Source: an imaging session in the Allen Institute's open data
# After the picture has gone: excitatory cells in the visual cortex of a mouse with nothing to do

A photograph appears for a quarter of a second and is replaced by grey. In the mouse described here, half of the cortical cells that distinguished one photograph from another were most active after it had vanished. Many were nearly silent while it was on the screen. They also followed a different rule from the cells that fired at its arrival: those weakened modestly after a single repetition, whereas the later cells mostly answered the tenth showing at least as strongly as the first.

The animal's idleness exposed two more things. Its small fidgets more than tripled activity at the deepest level imaged in primary visual cortex. And its eye crept steadily in one direction, jumped back and crept again, which changed the cells' favourite images more than an hour of viewing did.

## The circuit and the experiment

Primary visual cortex (V1) receives the thalamic relay from the eye mainly in layer 4, which drives layers 2 and 3 above it. These exchange signals with the neighbouring lateromedial area (LM), a next stage in the analysis of form.

This Allen Institute session followed 1,212 excitatory cells, 801 in V1 and 411 in LM, in a six-month-old male mouse. The cells made the calcium indicator GCaMP6f and were imaged about 11 times a second at four depths per area: 75, 175, 275 and about 340 µm. The upper two planes should lie in layers 2/3, and the deepest in layer 4 or the top of layer 5. "Activity" below means the summed size of calcium events, which mostly reflect bursts of spikes. Ranges in brackets are 95% intervals.

The mouse had been trained to lick when a repeating image changed, and had seen these eight images in 29 earlier sessions. On this day the spout was withdrawn. For an hour, images flashed for 250 ms with 500 ms of grey between them. The image changed 357 times, and 198 flashes were left out. Five minutes of grey came before and after, followed by ten showings of a 30-second film. The mouse exceeded 5 cm/s for only 2% of the session.

## Half of the selective cells fire after the image ends

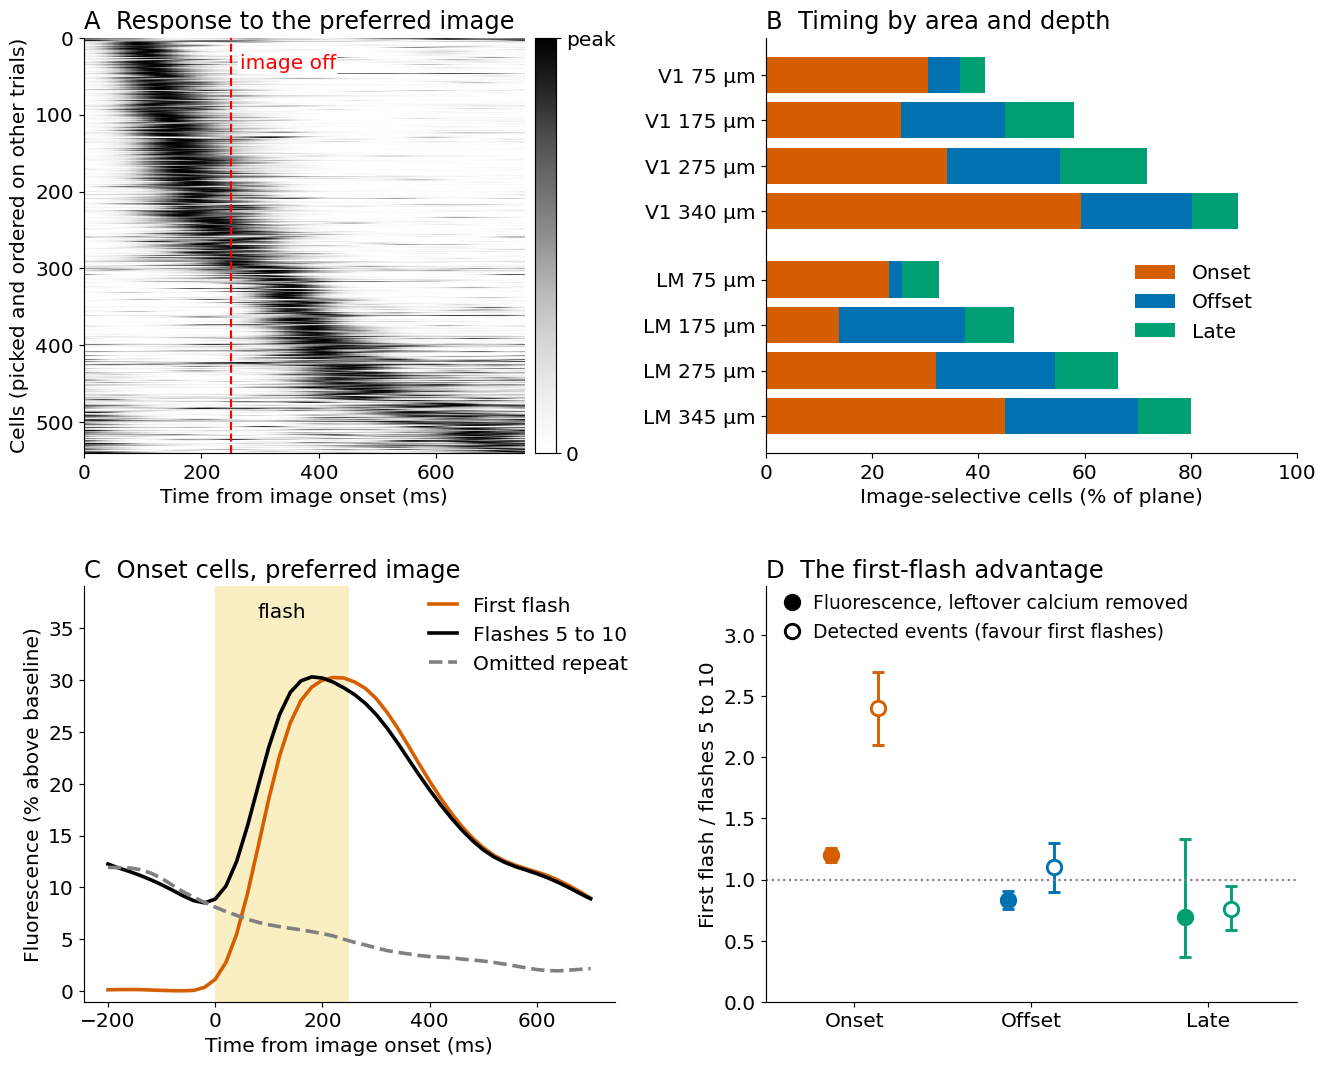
Of all cells, 765 (63%) distinguished among the images, against 1.5% when the image sequence was shifted in time. The fraction rose at every step down through the cortex: 41, 58, 72 and 89% in V1, and 33, 47, 66 and 80% in LM (panel B). This mostly reflects activity, since the deepest cells gave about five times as many events as the shallowest, and the steady rise disappeared when event numbers were equalised. The share of cells responding to gratings is also known to grow with depth (eNeuro 2020, PMC7092962), although faint deep cells are more easily overlooked.

The selective cells took turns across the whole cycle (panel A). There were 384 onset cells, most active during the flash, with a median peak at 170 ms. Another 240 were offset cells, peaking at 390 ms, and 141 were late cells, peaking at 640 ms. These names divide a continuum, but timing was a fixed trait: 89% of the cells selective in both of two separate halves of the trials kept their class. The later cells were the less dependable ones. Among the 218 reliable cells, those answering more than a tenth of their preferred flashes, they made up a third.

The after-response was most prominent at 175 µm, where offset and late cells formed 56% of the selective cells in V1 and 71% in LM. In V1 at that depth, onset cells peaked about 110 ms after the image appeared and offset cells about 100 ms after it disappeared. This was new firing and not lingering calcium. In the upper two planes, the typical offset cell's activity during the flash was only 4% of its activity afterwards, against about a quarter in the deeper planes. Across all depths, 96% of offset cells still brightened after the flash once the glow of the surrounding tissue was fully subtracted.

The population therefore kept announcing the image through the grey. Its activity identified the image on 92% of single flashes, 76% of the time in the next quarter second, and about half the time in the last part of the gap (chance is 12.5%). The code changed along the way. A readout fitted to the flash scored only 29% just after it, although the reverse transfer reached 60%. The trace was also brief: when a flash was omitted, accuracy fell to 21–23%.

The matching delays suggest a simple mechanism for offset cells. When a dark patch returns to grey, that part of the retina sees a brightening, so removing a picture resembles showing its negative. Late cells may instead be rebounding from inhibition. A delayed, feature-selective depolarisation is also known in mouse V1, but that late activity was not evident after flashes longer than 200 ms (PLoS Biology 2015, PMC4537103). All flashes here had the same length, so a true response to disappearance cannot be separated from a fixed delay.

## Onset cells weaken a little with repetition, and later cells do not

Onset cells reached the same peak fluorescence on the first flash of their image as on flashes five to ten, but the repeats rode on calcium left from the flash before (panel C above). Omitted flashes show how much was left. With that removed, the first response was 1.2 times (1.1–1.3) the later ones, and 1.4 times in the upper two planes. Essentially the whole drop came between the first and second flash, and one omitted flash restored about half of it. The advantage was the same when the mouse was motionless, so it needed neither movement nor reward.

For offset cells the same ratio was 0.83 (0.76–0.91), and for late cells an uncertain 0.7 (0.4–1.3). Offset cells in the two deep LM planes were an exception, at about 1.3. Detected events give the same ordering, with ratios of 2.4 for onset cells, 1.1 for offset cells and 0.76 for late cells (panel D). They exaggerate the advantage, however, because an equal rise in fluorescence was more often missed on a repeat. Fluorescence may err the other way, as leftover calcium can boost the indicator's next response, so the contrast between the classes is firmer than its size.

Within one cycle, then, the cortex gives an early report that leans towards what is new, followed by a report of what was shown that does not fade with repetition. Depressing synapses are a proposed basis for change detection in this task (PLoS Computational Biology 2021, PMC8480767), and they fit the rapid loss and partial recovery in onset cells. A general fatigue of the cortex fits poorly, since neighbouring cells were spared. Why the offset pathway escapes is unknown. One guess is that each flash hyperpolarises these cells and so resets them.

## Cells that fire during omissions are cells that favour a blank screen

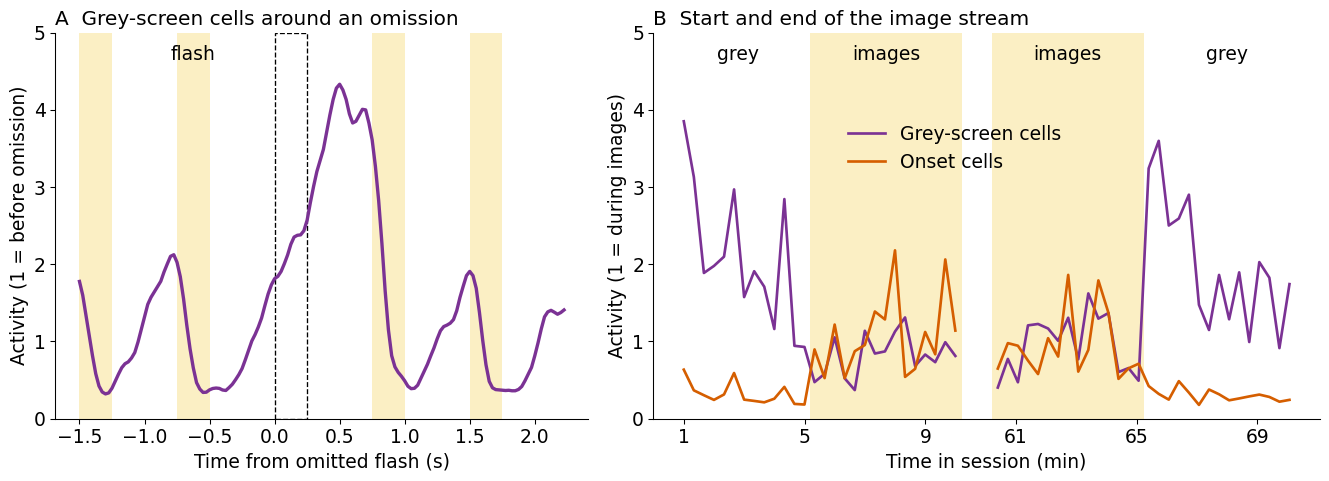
Sixty-three cells (5%), scattered through all eight planes, became more active when a flash was left out. Ordinary flashes tested in the same way yielded only a handful of such cells. On omissions not used to pick them, activity was about three and a half times that in ordinary cycles, and the rise remained when the mouse was motionless.

They could be mistaken for detectors of a broken prediction, but their timing argues otherwise (panel A). Each flash suppressed them. They began to recover about 200 ms after it ended and climbed until the next flash cut them off. During an omission the climb simply continued, with no distinct step when the image was due, and levelled off after about a second of grey. Twenty-seven of them were also late cells, so that their recovery depended on which image had gone before.

The same cells were active when no image could be expected (panel B). In the grey period before the first flash they were about twice as active as during the image stream. In the first minute after the stream ended they were 3.2 times as active, almost exactly the level they reached during omissions. Their activity waned over minutes in both grey periods, perhaps because they slowly adapt to a blank screen.

Release from inhibition driven by the images is the simplest explanation. It agrees with reports that firing ramps straight through omissions in this task (Science Advances 2025, PMC12094227), and that similar ramps occur in naive mice (Science Advances 2026, PMC13496207). VIP interneurons, which can disinhibit excitatory cells, show much the same ramp with familiar images (eLife 2020, PMC7043888). They are plausible partners, but none was recorded here.

## Cells that share an image stay only faintly coupled at rest

The grey screen changed which cells were active. The 63 grey-screen cells produced 14% of all activity during the images, but 36% in the opening grey period and 38% in the closing one, with just five of them supplying about half of that. Onset cells fell to about a third of their activity during the images.

During the images, onset cells that preferred the same picture waxed and waned together from flash to flash. Their correlation averaged 0.12 within an area and 0.11 between V1 and LM, against 0.03–0.04 for cells preferring different pictures. With movement, pupil size, eye position and first flashes accounted for, it was still 0.09 and 0.06. Onset cells were more loosely tied to offset cells preferring that same picture (0.05, or 0.03 after those corrections).

On the grey screen, onset cells sharing an image correlated at 0.007, and those preferring different images at 0.005, a difference within chance. Silence explains most of this fall. The typical onset cell gave only eight events on grey, and thinning its image responses to that number cut the correlation to 0.02. Fluorescence, which retains smaller signals, did show a faint excess for shared images (0.003 against 0.0005), no larger after the hour of viewing than before. Offset and late cells showed an excess even in their events (0.011 against 0.008), and it persisted in motionless periods (0.008 against 0.006).

Cells with the same preference thus keep a trace of coupling without the picture, as shared inputs or mutual connections would produce. Ten minutes of very sparse activity cannot show whether whole teams occasionally reactivate.

## A fidget amplifies deep V1

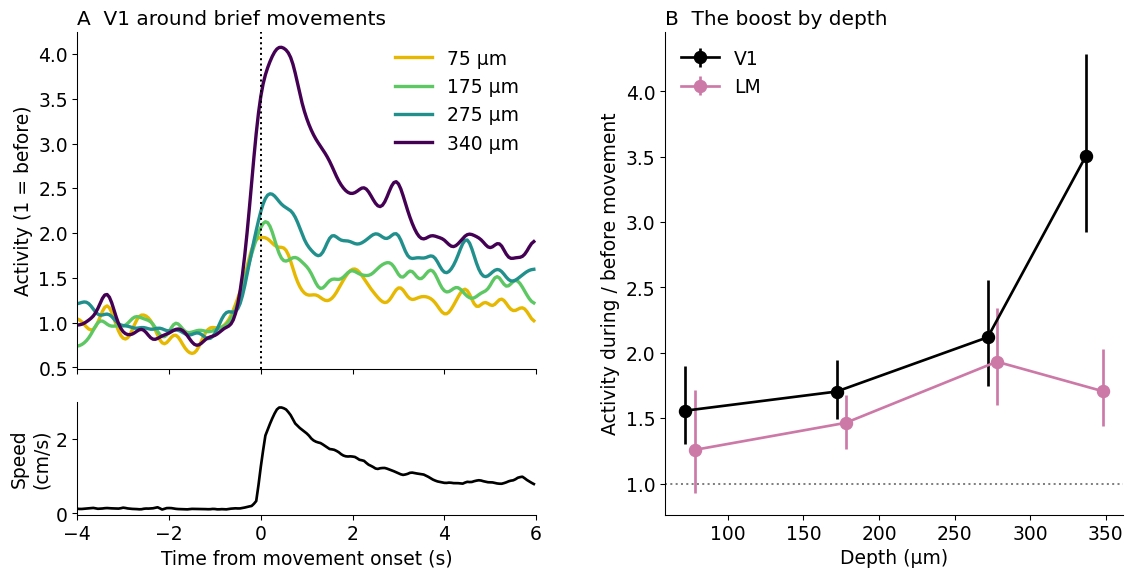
During the images the mouse made 133 brief movements from rest. They typically peaked at 4.5 cm/s and widened the pupil by 17%. In their first 1.5 seconds, V1 activity rose 1.6-fold at 75 µm, 1.7-fold at 175 µm, 2.1-fold at 275 µm and 3.5-fold (2.9–4.3) at 340 µm. At the deepest level 56% of cells were significantly recruited, compared with 7–9% in the upper two planes. LM rose only 1.3- to 1.9-fold and had no comparable jump at its deepest plane, though that held just 40 cells.

The deep V1 surge was half complete about 0.15 seconds before the wheel registered movement, when small shifts of the brain suggest the body was already stirring, and it peaked well before the pupil. It amplified visual responses, with onset cells there responding 2.9 times as strongly to their preferred image around movements. Offset cells at that depth gained about as much or more, whereas those at 175 µm gained nothing (0.94-fold). The surge did not require an image, since it was 3.3-fold across 21 movements on the grey screen.

It was equally present in movements without a rapid eye movement (3.3-fold) and in those that displaced the brain least (3.8-fold). It also survived full subtraction of the surrounding glow. The smaller rise in the upper two planes did not survive that subtraction and is less secure.

Locomotion is well known to strengthen responses in V1, and it modulates the visual thalamus too (Nature Communications 2018, PMC6242985). Here a few steps were enough. Stronger thalamic drive or a neuromodulator acting at that depth could explain the surge, although the cell bodies there, about 40% larger in area than those above, hint at layer 5 rather than the input layer. These are guesses, and movement cannot be separated from the arousal that came with it.

## Preferences survive the hour better than a shift of gaze

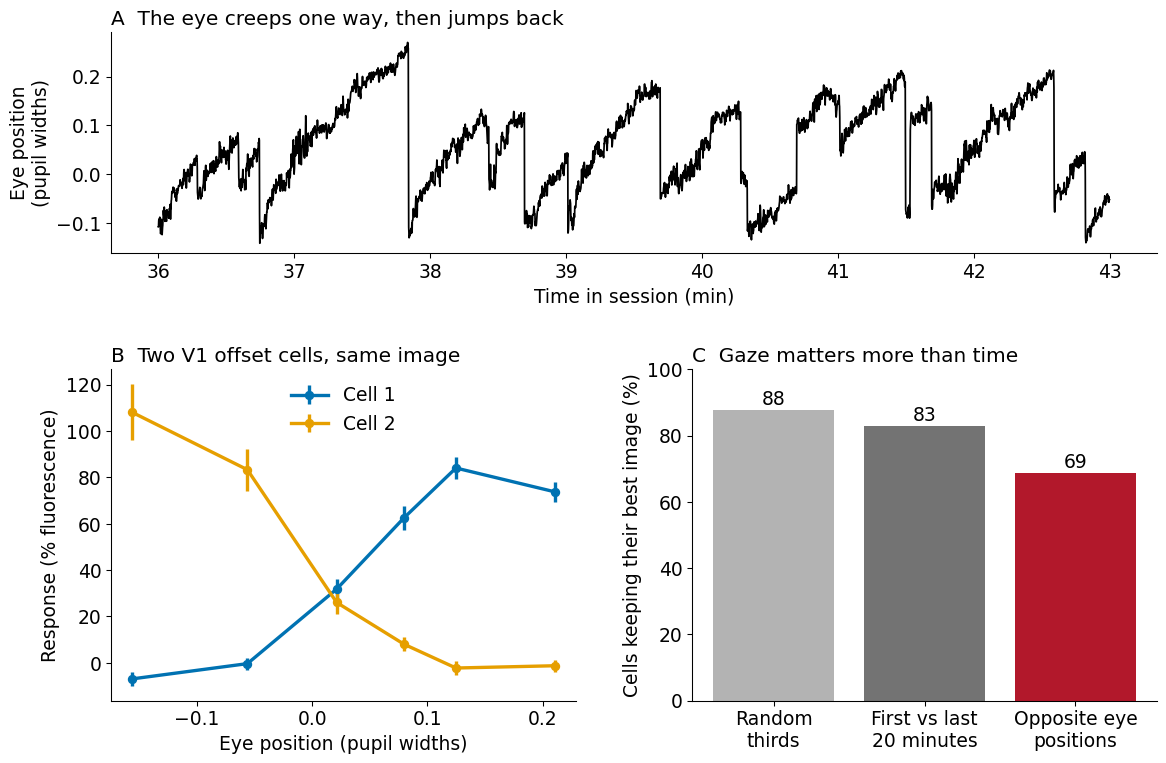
The eye traced a sawtooth (panel A). In virtually all of the roughly 130 intervals of more than about ten seconds between rapid eye movements, it drifted horizontally in the same direction. During the images, 78% of the rapid movements went the opposite way. Its usual range was about four tenths of the pupil's width. The cause of the drift is unknown.

These small shifts mattered. With the mouse still, and with pupil size and elapsed time accounted for, 91 of the 218 reliable cells (42%) depended on eye position. Across all 218, the median response was 2.8 times larger on a cell's better side than on its worse side, or 1.9 times in unfiltered fluorescence, where chance alone gives 1.2–1.3. Sixty-six cells favoured one side and 25 the other. Panel B shows two striking examples from the same V1 plane. Both answered the disappearance of the same picture, and one took over as the other fell silent. A change in overall arousal could hardly do that.

Time had less effect (panel C). Between random thirds of the trials, 88% of reliable cells kept their best image, which sets the ceiling allowed by noise. Between the first and last 20 minutes, 83% did, and even that small loss all but vanished when eye position was matched. Between opposite eye positions, only 69% did. A readout fitted to the first 20 minutes still identified about 89% of flashes in the last 20, within about two points of a readout fitted to that final period.

Gaze affected 50% of reliable V1 cells but only 23% of those in LM. This is what one expects if the eye slides image features across receptive fields, which are known to be larger in LM. Behavioural variation is known to contribute to apparent drift in cortical codes (eLife 2022, PMC9481246). In this mouse, a cell that seemed to change its preference may often just have been looking at a different part of the picture.

## Sparse firing conceals a reserve of visual cells

A typical flash drew a detectable event from 0.9% of the cells, about eleven of those recorded, or from 2.1% if the grey after it is included. The median selective cell answered only 5% of the flashes of its best image, and just 22 cells answered more than half. Tuning was narrow, with a median sparseness of 0.77 on a scale where 0 means equal responses to all eight images and 1 means a response to only one. The busiest tenth of the cells produced 57% of the activity.

Single events varied widely. The median one raised fluorescence by 70%, while the largest 1% raised it by about 700% or more. Isolated events decayed by half in roughly a quarter of a second. The median cell produced 0.8–0.9 events per minute on grey, 1.5 during the images and 3.1 during the film. Single spikes are often missed, so these figures understate firing.

The film showed that many of the quiet cells were not blind. It raised total activity 2.3-fold over the familiar images (1.7-fold in fluorescence transients), and 2.4-fold when only motionless periods were compared. The 447 cells with no image preference became about five times as active as during the images and three times as active as on grey, and 44% of them fired at repeatable moments in the film. That is no less than the 39% of image-selective cells that did so. Indifference to the eight pictures thus said almost nothing about whether a cell could carry visual information.

Eight still pictures probably just miss the features that many cells need, motion among them. Long familiarity may add to the silence, since familiar images are known to evoke less activity than new ones (eLife 2020, PMC7043888). Cells were found only if they were active at some point, which favours this result, and one session in one mouse cannot tell narrow tuning from learned suppression. Nor can it say whether the prominent after-responses were built by training or were there from the start.

